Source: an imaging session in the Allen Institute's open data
# In layer 5 of visual cortex, strong contrast quietens many of the cells that are busiest at rest

A stronger image ought to make the output layer of visual cortex work harder. In this mouse it did so only up to a point. As a drifting grating went from faint to bold, a few sharply tuned layer 5 neurons switched on, while a larger set lost about two thirds of their activity. The losers tended to be the cells most active when the screen was empty. Total activity stopped growing at 20% contrast, yet the population went on getting better at signalling which way the grating moved. Contrast changed which cells were active more than how much activity there was.

This is unexpected, because a survey of the same mouse line with very similar gratings found that layer 5 cells almost all prefer high contrast (Millman et al., 2020, eLife). The recording probably also caught the tips of some of these neurons' dendrites, some 300 µm above their cell bodies, giving a view of both ends of the same cell.

## The cells and the experiment

Layer 5 pyramidal neurons carry much of the output of primary visual cortex. Some project to other cortical areas and the striatum, others to the superior colliculus, thalamus and brainstem. Many send a long apical dendrite up to layer 1, where it spreads into a tuft among axons from distant parts of the brain. The Rbp4-Cre line labels both projection classes. Here it made them express GCaMP6f, a protein that brightens when calcium enters and mainly reports bursts of spikes.

One female mouse, nearly six months old, watched a screen for about an hour, head-fixed on a disc and with no task. A 400 µm square of primary visual cortex was imaged about 9.5 times a second at eight depths. Four planes, 280–370 µm deep, held cell bodies. That is shallow for layer 5, so their identity rests on the mouse line. Four more planes, 20–35 µm deep, held the labelled mesh of fine processes, or neuropil, of layer 1.

Gratings drifted in eight directions for two seconds, with one second of grey between them. Two blocks varied contrast from 5% to 80% at one cycle per second (1 Hz). Two others varied the drift rate from 1 to 15 Hz at 80% contrast. The 1,120 trials included 28 blanks, and six minutes of grey screen divided the session.

Many neurons appeared in more than one plane. Counting each once leaves 66 active cells, five of which may be dendritic trunks. Of the 66, 46 distinguished between grating directions. Below, "activity" means firing as inferred from calcium, and ΔF/F is the rise in fluorescence over a cell's baseline. The measurements all come from this one session. Mechanisms are proposals, since no inhibitory cell was recorded and nothing was manipulated.

## Contrast trades one set of cells for another

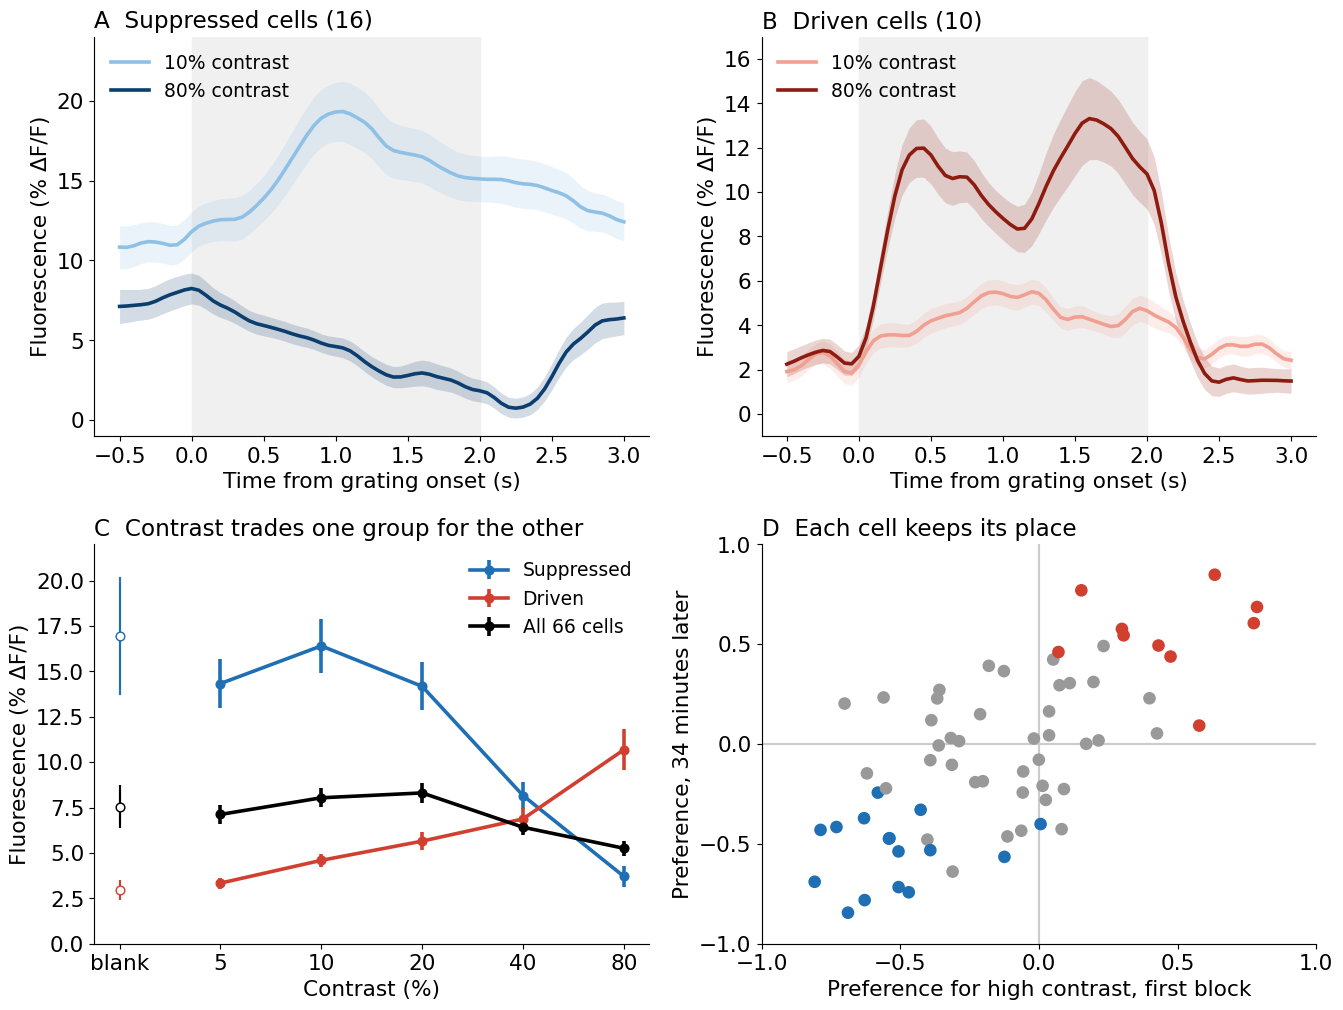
*A, B: Average responses of the two groups. Grey shading marks the grating; coloured bands and bars are standard errors across trials. C: Fluorescence at each contrast. D: Each cell's contrast preference in two separate blocks, from −1 (faint gratings only) to +1 (strong gratings only).*

Sixteen cells, about a quarter, were reliably less active at 80% contrast than at 5–20%. I call them suppressed cells. Ten driven cells did the opposite, typically tripling their activity. The other 40 lay in between, so these groups are the two ends of a continuum. A cell's position on it was stable: preferences measured 34 minutes apart had a rank correlation of 0.66.

The suppression was deep. The 16 cells lost 73% of their activity, and the most suppressed cells of either block lost 65–69% in the other block. As a group they were suppressed in all eight directions, and they fell well below their level on blank trials, to 3.7% ΔF/F from 17%. With the mouse still, the fall was smaller, to 3.2% from 8.5%. The effect was present in each cell's uncorrected fluorescence. By chance these cells started somewhat lower before the strongest gratings, but all 16 remained suppressed once that was allowed for.

Whether faint gratings truly excite them is less clear. Eleven of the 16 became more active when a 10–20% grating appeared, but the group did not rise above its level on blanks. Part of the rise could be recovery from the previous grating.

Across all 66 cells, mean fluorescence fell from 8.3% ΔF/F at 20% contrast to 5.3% at 80%. That fall owes much to the large signals of the suppressed cells, and something to more movement on the 20% trials. The number of calcium transients, the brief flashes that mark bursts, was simply flat, at 2.5 per cell per minute at both contrasts. Information kept growing regardless. The direction of a single held-out grating could be read from the population on 20% of trials at the lowest contrast, 45% at 20% contrast and 65% at the highest, where guessing gives 12.5%.

The likely cause is inhibition that grows with contrast. Millman and colleagues found that somatostatin interneurons respond to high-contrast gratings of every direction, while the VIP interneurons that restrain them prefer low contrast, with a changeover near 20%. The suppressed cells began to give way just above that point. A pyramidal cell with strong, well-matched visual input could overcome such inhibition, and its neighbours would sink beneath it.

Why the survey saw so little of this in layer 5 is an open question. Its way of classifying cells differed, but averaging over directions cannot be the whole explanation. Among the 32 cells here that responded clearly in the contrast blocks, 15 peaked at 20% contrast or less even in their best direction.

## The suppressed cells tend to be busy on a grey screen

With the mouse still and the screen grey, layer 5 was sparse. The median cell produced 0.9 transients a minute, and seven cells supplied nearly half of all activity. This resting activity partly predicted what contrast would do to a cell. Suppressed cells produced a median of 1.8 transients a minute and driven cells about 0.6. Across all 66, resting activity and preference for low contrast had a rank correlation of 0.43, and half of the 16 busiest cells were suppressed.

The driven cells stood out for their tuning. On an orientation selectivity scale from 0 to 1, measured in the drift-rate blocks, they scored a median of 0.65, against 0.26 for suppressed cells and about the same for the rest. A strong grating therefore shifts activity from spontaneously active cells of ordinary tuning towards selective, normally quiet ones. Accordingly, the ranking of cells on the grey screen closely matched their ranking under a 10% grating (correlation 0.87), and much less their ranking under an 80% grating (0.51).

Resting activity showed little trace of visual tuning, though six minutes of sparse firing could hide a weak one. Pairs of cells were only weakly correlated on grey, averaging 0.035. Pairs that fluctuated together at rest tended also to fluctuate together from trial to trial during gratings (the two sets of correlations agreed at 0.34), but they were hardly more likely to share direction tuning (0.03). Shared input related to the animal's state would produce this pattern. Nor did the suppressed cells fire as a tight team, since their own average correlation was only 0.06.

One guess is that the two ends of the continuum are enriched for the two projection classes, because cells projecting below the cortex are generally described as more active and more broadly tuned. The anatomy here gives little support. The groups were intermingled at similar depths, and a difference in diameter (18 µm for suppressed cells, 15 µm for driven) was not significant. A plainer explanation is that inhibition reaches all cells but shows best in those with activity to lose.

## Movement doubles activity, and contrast may steer the gain

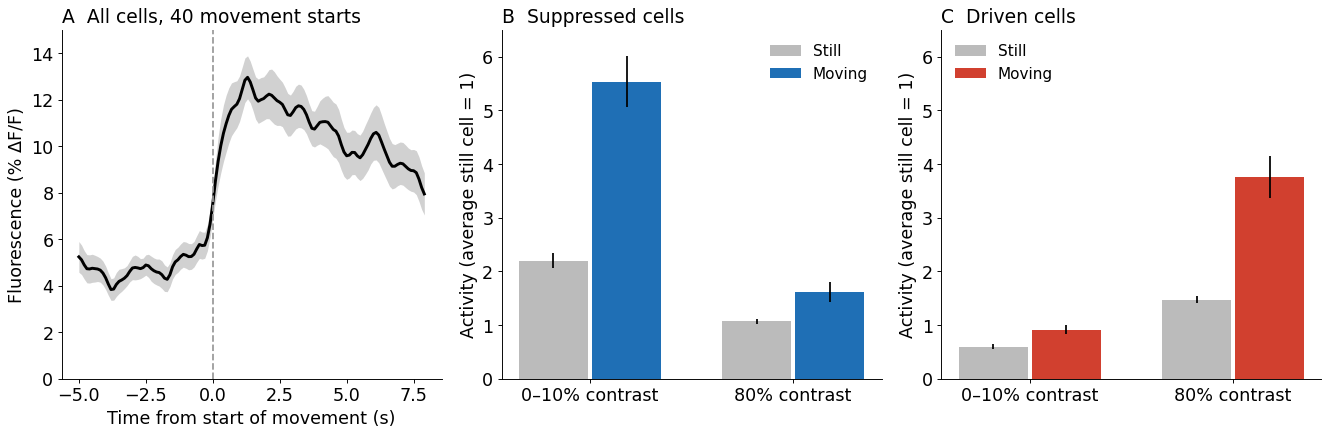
*A: Mean fluorescence as the mouse starts to move. B, C: Activity of the two groups on still and moving trials, with weak or absent gratings and with strong ones of all drift rates.*

The mouse moved for 18% of the session, mostly slowly, with about half of that movement packed into ten minutes of the second half. Movement raised population activity 2.2-fold. Thirty-nine cells were significantly enhanced and two were reduced. Each cell's sensitivity was stable, correlating at 0.76 between the first 40 minutes and the remainder.

Speed hardly mattered. Shuffling at 1–3 cm/s raised activity 2.2-fold, and running above 20 cm/s raised it 2.7-fold. Across 40 starts from rest, activity nearly tripled within the first second. Displacement of the tissue is an unlikely cause, since silent outlines in the same planes brightened only a tenth as much as active cells.

This resembles a switch of state. Cholinergic axons in visual cortex carry a nearly all-or-none signal of locomotion, and stimulating them enhances layer 5 responses (Yogesh and Keller, 2024, eLife). One observation warns against crediting locomotion itself: the mouse ran at about 12 cm/s for the first 80 seconds of the session, and activity was no higher than at rest. The relevant variable may be a kind of arousal that usually accompanies movement. No pupil or eye measurements were available to test this.

Which cells received the extra activity seemed to depend on the screen. With blanks or faint gratings, movement raised the suppressed cells 2.5-fold and the driven cells 1.5-fold. With 80% gratings the gains were reversed, at 1.5-fold and 2.6-fold. Twelve of the 16 suppressed cells had the larger gain when the screen was faint, whereas individual driven cells were inconsistent. At high contrast, direction could be read correctly on 80% of moving trials against 62% of still ones.

A strong 1 Hz grating cancelled the effect of movement on the suppressed cells, as would be expected if movement raised both their excitation and the visually recruited inhibition opposing it. But under faster gratings movement still doubled their activity. Their difference in gain also came from the last 23 minutes, when the mouse was most active, and was absent in the first 40, so this result is tentative.

## Suppression is prompt, and layer 1 stays active

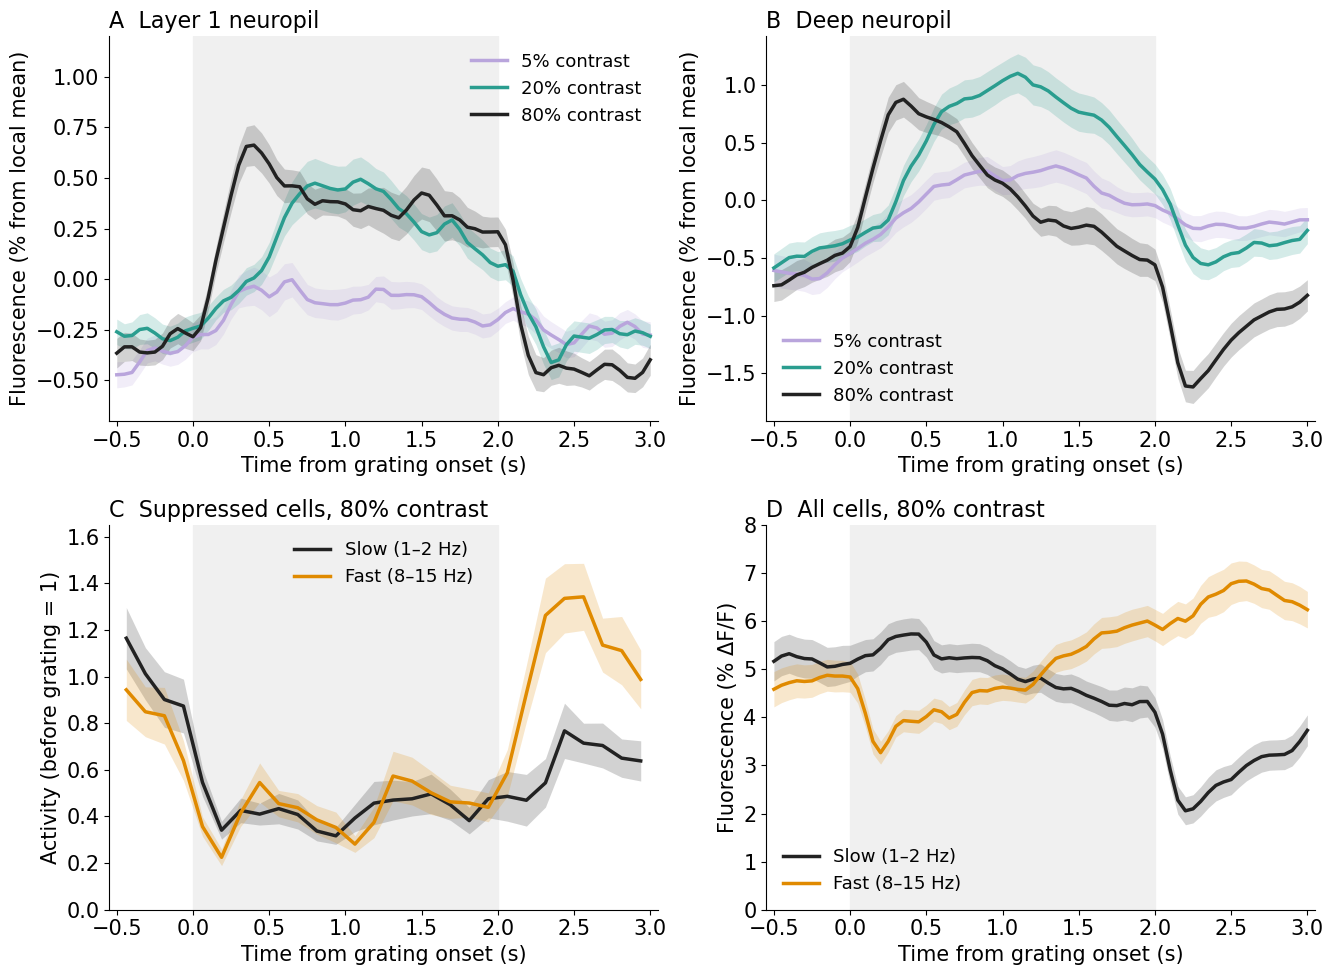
*A, B: Neuropil near the surface and around the cell bodies, at three contrasts. C: Inferred firing of the suppressed cells, with timing uncertain by about 0.1 seconds. D: Mean fluorescence of the 66 cells during and after slow and fast gratings.*

The neuropil pools many labelled dendrites and axons, so its small signals give a smooth record of timing. At first it behaved conventionally, responding sooner to higher contrast. The deep neuropil reached half its peak about 0.15 seconds into an 80% grating and 0.45 seconds into a 20% grating. Layer 1 took about 0.2 and 0.5 seconds.

Then the two depths parted. At 80% contrast the deep signal peaked within half a second and slid back. Late in the grating it lay a full percentage point below the response to 20% contrast, a gap about as large as the response itself. Layer 1 showed no such reversal, holding the same level at both contrasts. All four deep planes preferred 20% to 80% contrast, and none of the four superficial planes did. Stray screen light would not produce delays that depend on contrast, or this split between depths.

The suppression itself was much quicker than this slide. In the drift-rate blocks, the suppressed cells' activity fell to about a third within 0.3 seconds of grating onset, with no opening burst, and stayed at 40–50% thereafter. In the contrast blocks, 80% gratings halved it just as quickly. Fluorescence takes a second or more to fade once firing stops, so the deep signal probably sums a quick rise in some cells and the afterglow of others. Changes in blood volume may contribute, since gratings dim even activity-independent fluorescence in layer 5 (Yogesh et al., 2025, eLife).

Such speed suggests quickly recruited inhibition, or a withdrawal of excitation. The layer 1 result is awkward for the simplest somatostatin story, because those cells are known for inhibiting tufts. Perhaps the suppression acts nearer the cell body. Alternatively, the layer 1 signal may be dominated by driven cells or by labelled axons from elsewhere, which cannot be separated here.

## Fast gratings begin with a pause, and slow gratings end with one

Slow and fast gratings produced similar amounts of activity overall, but nearly opposite time courses of fluorescence (panel D above). The onset of an 8–15 Hz grating quietened the population for about a quarter of a second, cutting transients from 1.8 to 0.7 per cell per minute. Gratings at 1–2 Hz caused no clear drop, because other cells fired soon enough to replace the suppressed ones.

Slow gratings left their pause at the end. In the grey second after a slow grating, mean fluorescence was 3.0% ΔF/F, against 6.6% after a fast one and 7.4% after a blank. Fourteen cells were significantly more active after fast gratings than after slow ones, and none showed the reverse. Both effects appeared in both drift-rate blocks, and the trough after slow gratings was clear only at 40% and 80% contrast.

The suppressed cells were held down about equally at every drift rate, but they escaped at different times (panel C). After a fast grating their activity promptly rose 2.4-fold, back to its blank level. After a slow grating it reached only about half that level. Their apparent response to the end of a fast grating is thus probably release from suppression.

A possible explanation is that both pauses expose inhibition when excitation is missing. An abrupt fast grating may engage quick inhibitory cells before pyramidal cells can follow it. A slow, strong grating may leave inhibition or adaptation that outlasts the stimulus. Either way, the grey second between gratings is no neutral baseline for these neurons: it still reflects what was just shown.

## Large bursts appear at both ends of the cell

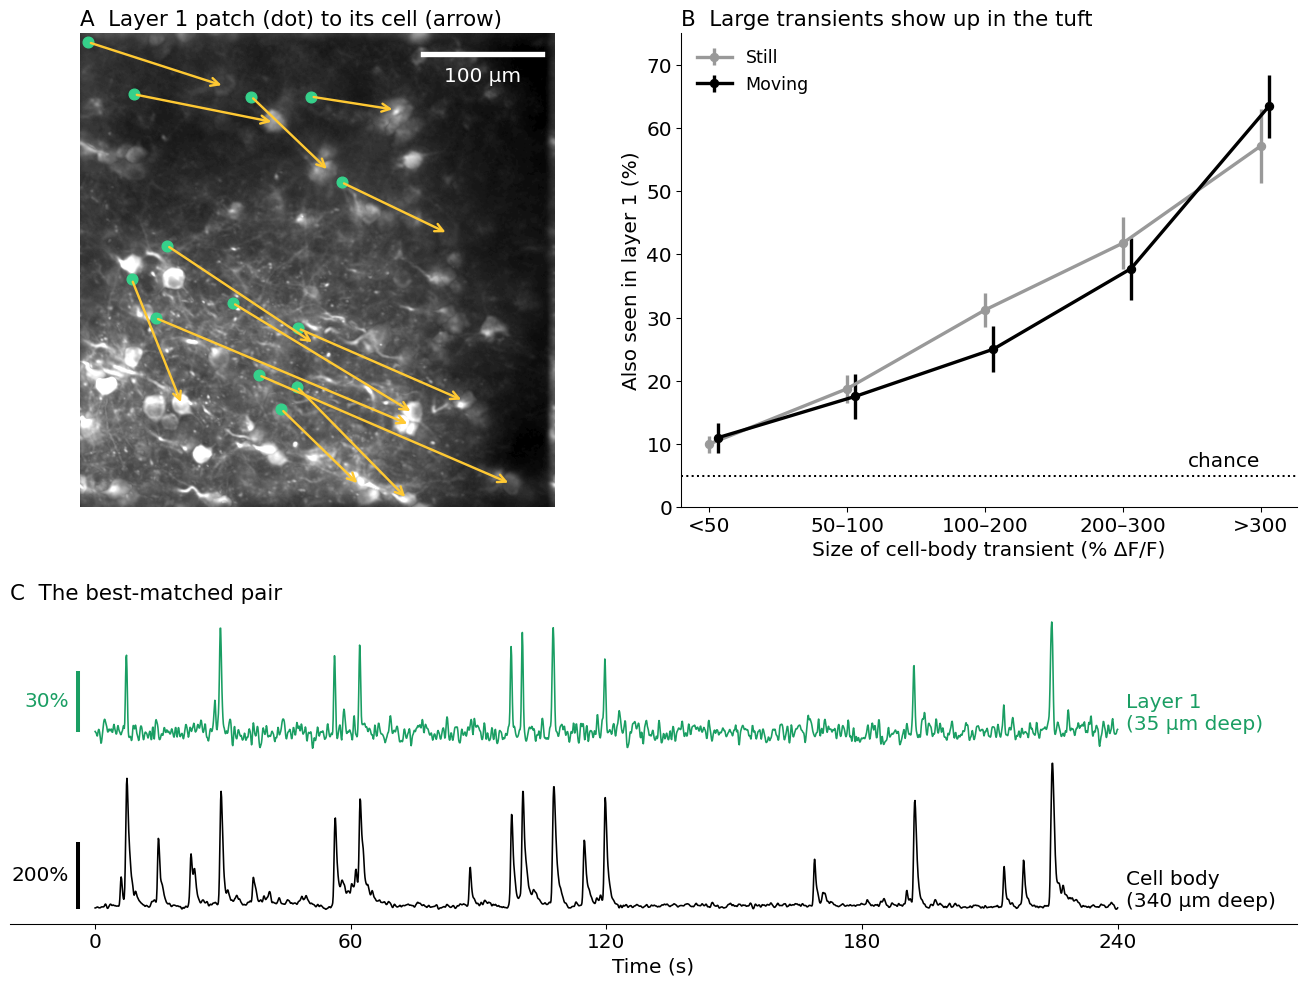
*A: Thirteen layer 1 patches and the deep cells whose activity they share, drawn over an image of the deep planes. B: How often a cell's transient was also detected in its patch. C: Four minutes from the best-matched pair.*

Of 46 small patches sampled in layer 1, 17 shared activity with a particular deep cell beyond the fluctuations common to the whole field. They pointed to 13 cells. The correlations were modest, 0.12–0.44, as expected when a patch contains branches of many neurons, but time-shifted traces never exceeded 0.07. Twelve of the 17 patches picked the same partner in each half of the session.

Geometry supports the match. Every partner lay to the same side of its patch, a median of 120 µm away, an alignment that none of 10,000 random pairings reached. Parallel apical dendrites running at a slant to the microscope's axis would give this pattern, whereas light leaking between planes would link points directly above one another. The patches very probably contain those cells' own tufts, although the dendrites were not traced.

The tuft signal grew with the size of the event below. Cell-body transients under 100% ΔF/F were detected in layer 1 on 13% of occasions, where chance is 5%. Those over 300% were detected on 61%. Movement made little difference: transients over 200% appeared in the tuft 50% of the time during movement and 47% otherwise.

Direct imaging of identified dendrites found that coupling between cell body and tuft is strong, favours large events and is unchanged by locomotion (Francioni et al., 2019, eLife). Rapid bursts probably open calcium channels far up the dendrite. Whether weaker firing fades on the way cannot be told here, because noise produces most of the trend: a faint, strictly proportional copy of the cell body's signal would be detected for about 9% of small transients and 45% of the largest.

## What this suggests about layer 5

In this one patch of cortex, contrast shifted the balance of the output. On a grey screen, the quarter of cells that contrast suppresses supplied about half of all activity. A strong, slow grating promptly turned them down, to about a seventh of the total, while the share of the selective, driven cells rose from under a tenth to about a third. If the two sets project to different places, contrast would change where visual cortex sends its signals as well as what they say. That is a guess, and testing it will require the same measurements in more mice and in cells whose targets are known.

